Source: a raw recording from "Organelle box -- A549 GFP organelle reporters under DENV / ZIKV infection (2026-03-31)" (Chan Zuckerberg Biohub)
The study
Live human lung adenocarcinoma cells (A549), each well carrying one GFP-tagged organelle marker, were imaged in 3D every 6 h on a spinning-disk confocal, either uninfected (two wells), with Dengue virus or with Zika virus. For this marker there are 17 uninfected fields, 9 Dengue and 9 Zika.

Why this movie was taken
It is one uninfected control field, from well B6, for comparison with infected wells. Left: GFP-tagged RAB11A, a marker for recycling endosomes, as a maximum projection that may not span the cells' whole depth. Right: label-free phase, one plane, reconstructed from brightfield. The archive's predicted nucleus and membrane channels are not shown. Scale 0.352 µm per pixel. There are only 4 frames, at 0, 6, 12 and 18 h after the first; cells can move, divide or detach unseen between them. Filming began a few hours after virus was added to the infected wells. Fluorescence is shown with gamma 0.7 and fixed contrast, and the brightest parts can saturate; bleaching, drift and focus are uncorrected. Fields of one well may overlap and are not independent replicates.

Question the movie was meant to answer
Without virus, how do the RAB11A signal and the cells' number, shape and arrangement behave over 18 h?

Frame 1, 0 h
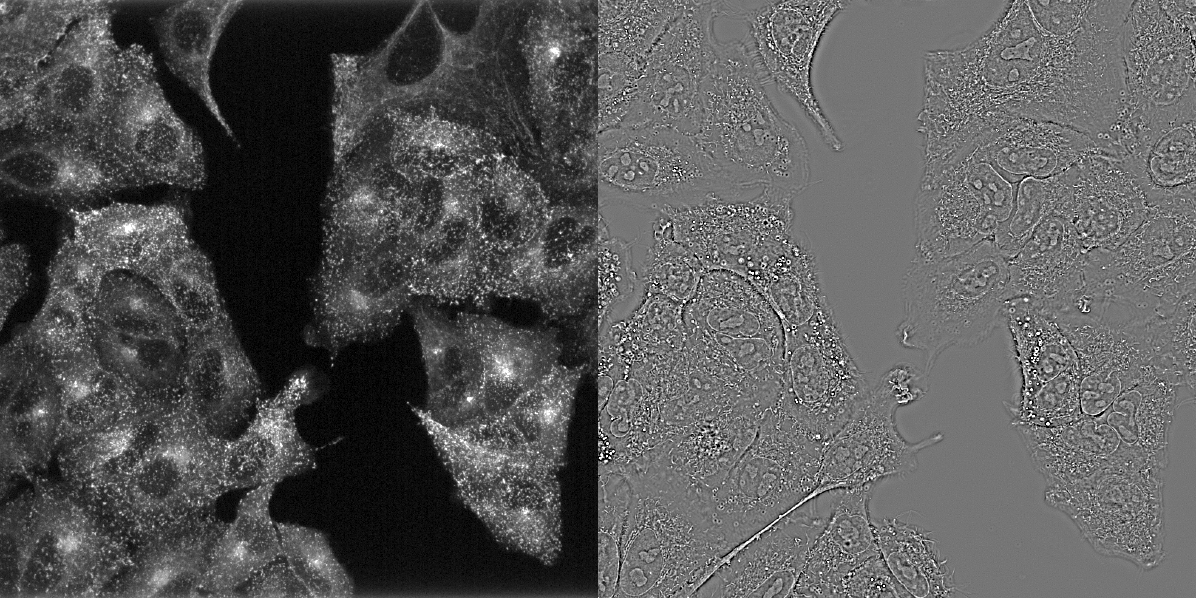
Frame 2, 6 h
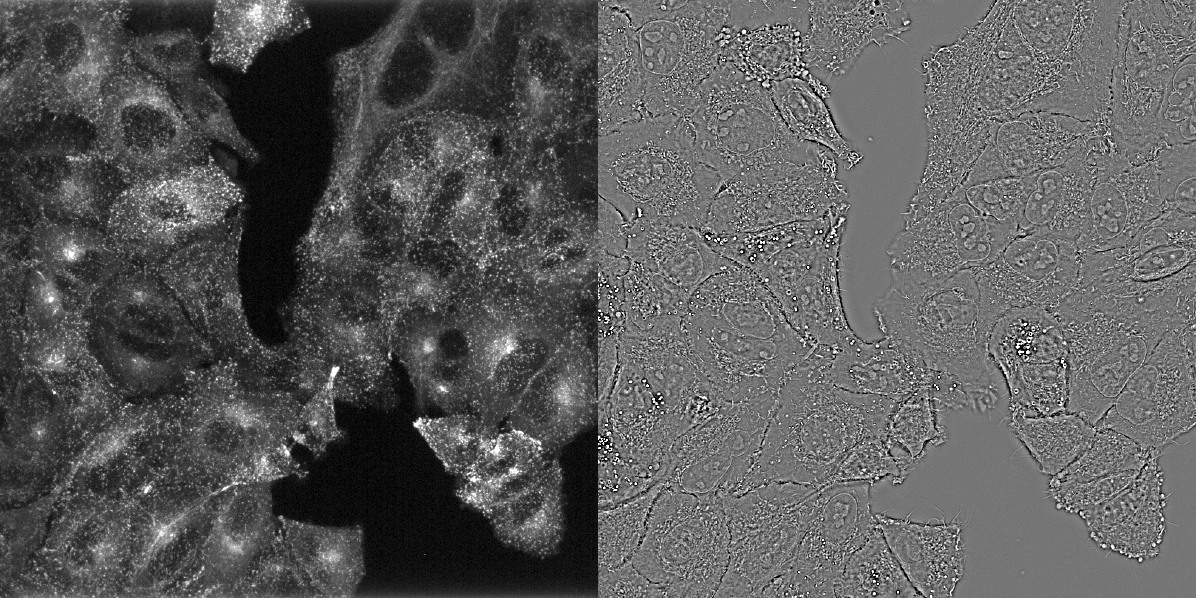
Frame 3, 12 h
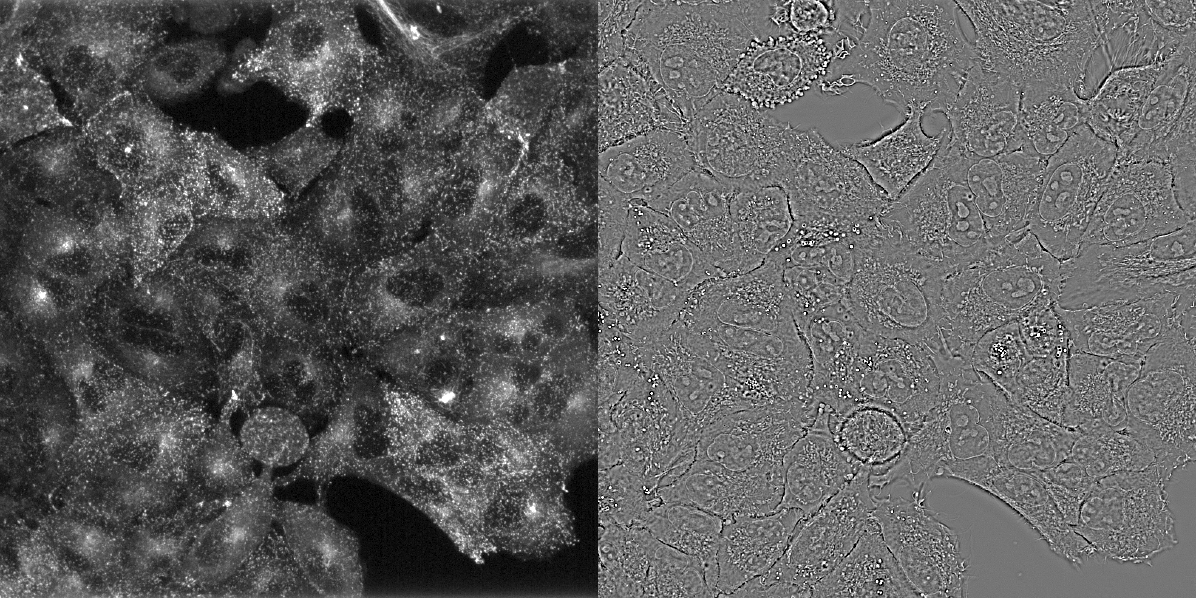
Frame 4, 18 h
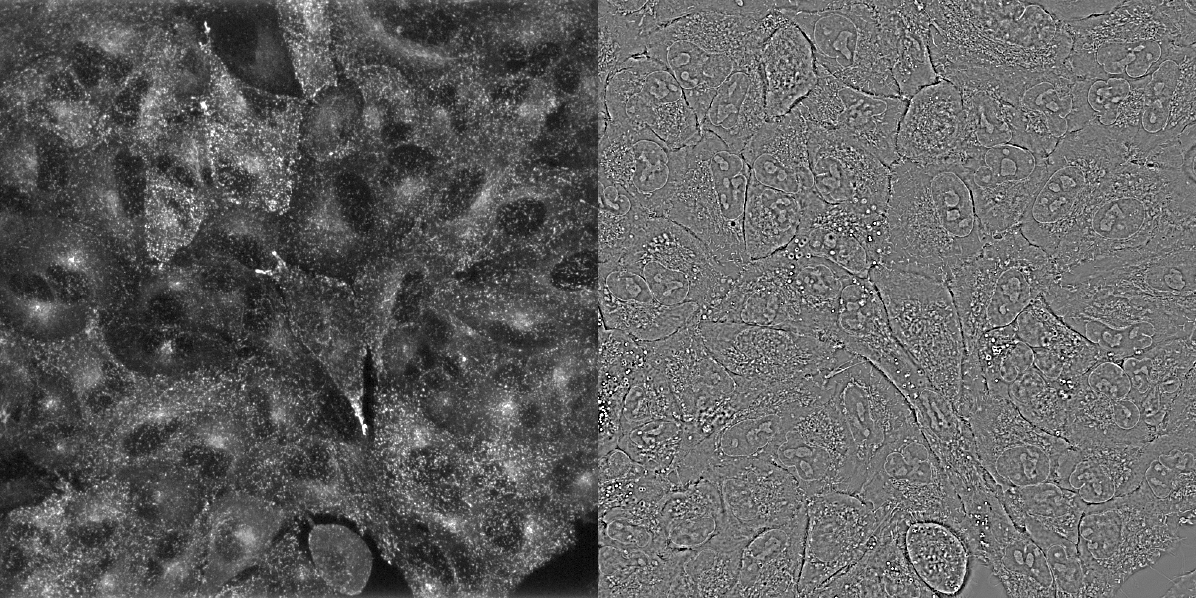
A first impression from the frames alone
RAB11A is concentrated at opposite pointed ends of what looks like one cell, the lower end beside a narrow slit. At 18 h very bright RAB11A fills the forked upper corner and the lower tip of a wedge-shaped cell, far brighter than puncta in its body, and a thin dark slit lies beside the lower tip. Enrichment at both ends does not fit simple delivery to one leading edge. Inference: the cell may be held by adhesions at both ends, with recycling endosomes jammed or retained in tapering, stretched processes, or supplying adhesion proteins at points of high tension. If so, RAB11A tips would mark mechanically loaded corners, not the direction of migration. Thicker or folded membrane in a projection could also brighten tips.

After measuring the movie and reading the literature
Recycling-endosome marker fills opposite corners of one wedge-shaped cell
In what is probably one lung cancer cell in a closing sheet, the marker for recycling endosomes is packed into thin points at two of its three corners; at least one such bright point was seen in all six movies examined, and nothing here tests whether they mark tension.

The tests that would settle the cause cannot be run here: no volume, membrane or adhesion marker, no z-stack, and 6 h between frames. What follows is a description of one wedge at one time, with an inferred explanation.

As the gap between two islands of uninfected A549 cells closed, a wedge-shaped cell lay in mid-sheet at 18 h. Its recycling-endosome marker is concentrated at two of three corners, a forked upper left process and a thin lower point. In fixed discs the tips reach 0.57-0.71 of full scale, against 0.17 for the body mean and 0.06 at the third corner. The contrast is real but was overstated: single body puncta reach 0.75, and whole tip boxes average only 0.26-0.40. Clipping hides the true peaks.

The wedge is probably one cell, since phase and GFP outlines agree. But its upper left edge is weak, and no nucleus is visible inside. The slit has background-level GFP and cell-like phase texture, so it may be a gap or a nearly unlabelled strip.

Bright tips are not peculiar to this cell. About 18 of the 72 strongest detector hits looked like tips or corners, with at least one in each of six movies, uninfected, Dengue and Zika; two uninfected movies gave one each. They were picked by eye. Two more cells of this movie may carry several bright corners.

Do sharp corners attract RAB11A? At edges facing empty space, median brightness was the same at sharp corners and straight edges (0.550 and 0.547). Very bright sites were slightly commoner at corners (12 of 298 against 80 of 3,745). The test passed only four of six tips visible by eye and missed corners inside the sheet, so it neither proves nor excludes an effect.

The best reading, about 50%, is that endosomes cluster in narrow processes of a motile cell: a tail below a broad lamella, and small processes among neighbours above. The main rival is projection: thick or folded tips, or a cell lying above or below. A maximum projection does not sum depth, but it can place separate cells in one spot. Mechanical load was never measured, so that claim cannot be judged.

No paper accompanies the record. The nearest work opened pulls Rab25 endosomes to a cell's rear and sees protrusions there (PMC12227070); GFP-Rab11A in A549 has been tracked in detail (PMC6946661). What is left as new is one candidate cell with spontaneous accumulation at two ends. The searches were few.

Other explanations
1. Projection or thickness: a thick tip, folded membrane, or signal from a cell above or below shown in the same place. For: small tips in narrow places; no volume dye or z-stack. Against: a maximum projection does not sum depth; the third corner is dim. About 25%.
2. Tension or adhesion at loaded corners (first reader). For: tips lie at tapered points and border vertices; weak excess of very bright sites at gap-facing sharp corners (12 of 298 vs 80 of 3,745 above 1.3, p=0.04; sites not independent). Against: load is not measured; 1 of 3 wedge corners is dim; median brightness at sharp corners equals straight edges (0.550 vs 0.547, 347 and 2,353 tiles, p=0.47). The test is blunt: 4 of 6 tips chosen by eye passed 1.3, the others scored 1.05-1.07, and mid-sheet corners were not covered. About 10%.
3. Ordinary delivery to a protrusion at each end. For: RAB11-family endosomes at protrusions are published. Against: the lower end looks like a tail. About 15%.
4. Separate doubt, compatible with any of these: the two ends belong to different cells. About 25%, from the missing nucleus and the weak upper edge.
5. Display or whole-frame artefact: rejected; clipping lowers contrast.

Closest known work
Nearest: PMC12227070 (opened, passages read). Same: RAB11-family (Rab25) endosomes gather at protrusions, and moving them magnetically to the cell rear makes protrusions there. Differs: ovarian cancer cells, Rab25, imposed position. Left as new: only a candidate spontaneous accumulation of RAB11A at two ends of one A549 cell in a sheet, in one cell at one time.
PMC6946661 (opened, passages): same cell line and GFP-Rab11A; apical concentration, peripheral signal after microtubule loss; no tip clusters in the passages read.
PMC10323252 (opened, passages): Rab4/Rab11a/Rab25 neighbours linked to motility; Rab25 vesicles towards the leading edge of pseudopods; warns that Rab overexpression can mislocalise.
PMC5739595 (opened, passages): RCP, a Rab11 effector, in A549 motility; polarised N-cadherin recycling from rear to front.
PMC9081326 (opened, passages): KIF13A and recycling endosomes; no tip accumulation in the passages read.
Not opened: PMC9203059 (endogenous Rab11-family control) and PMC6863396 (rear membrane tension, caveolae), both from a check.

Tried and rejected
- Bright-spot detectors: mostly perinuclear hits; tips picked by eye, so no rate per cell is claimed.
- Gap-edge corner test: no median difference, weak excess in the bright tail, limited sensitivity (4 of 6); it neither proves nor excludes corner enrichment.
- Thresholded tip means as a ratio to the body: dropped, since thresholding selects bright pixels.
- Slit as empty space: not settled.
- Tracing the wedge back to 12 h by eye: failed.
- Infected versus uninfected frequency: not compared, one field of each virus opened.

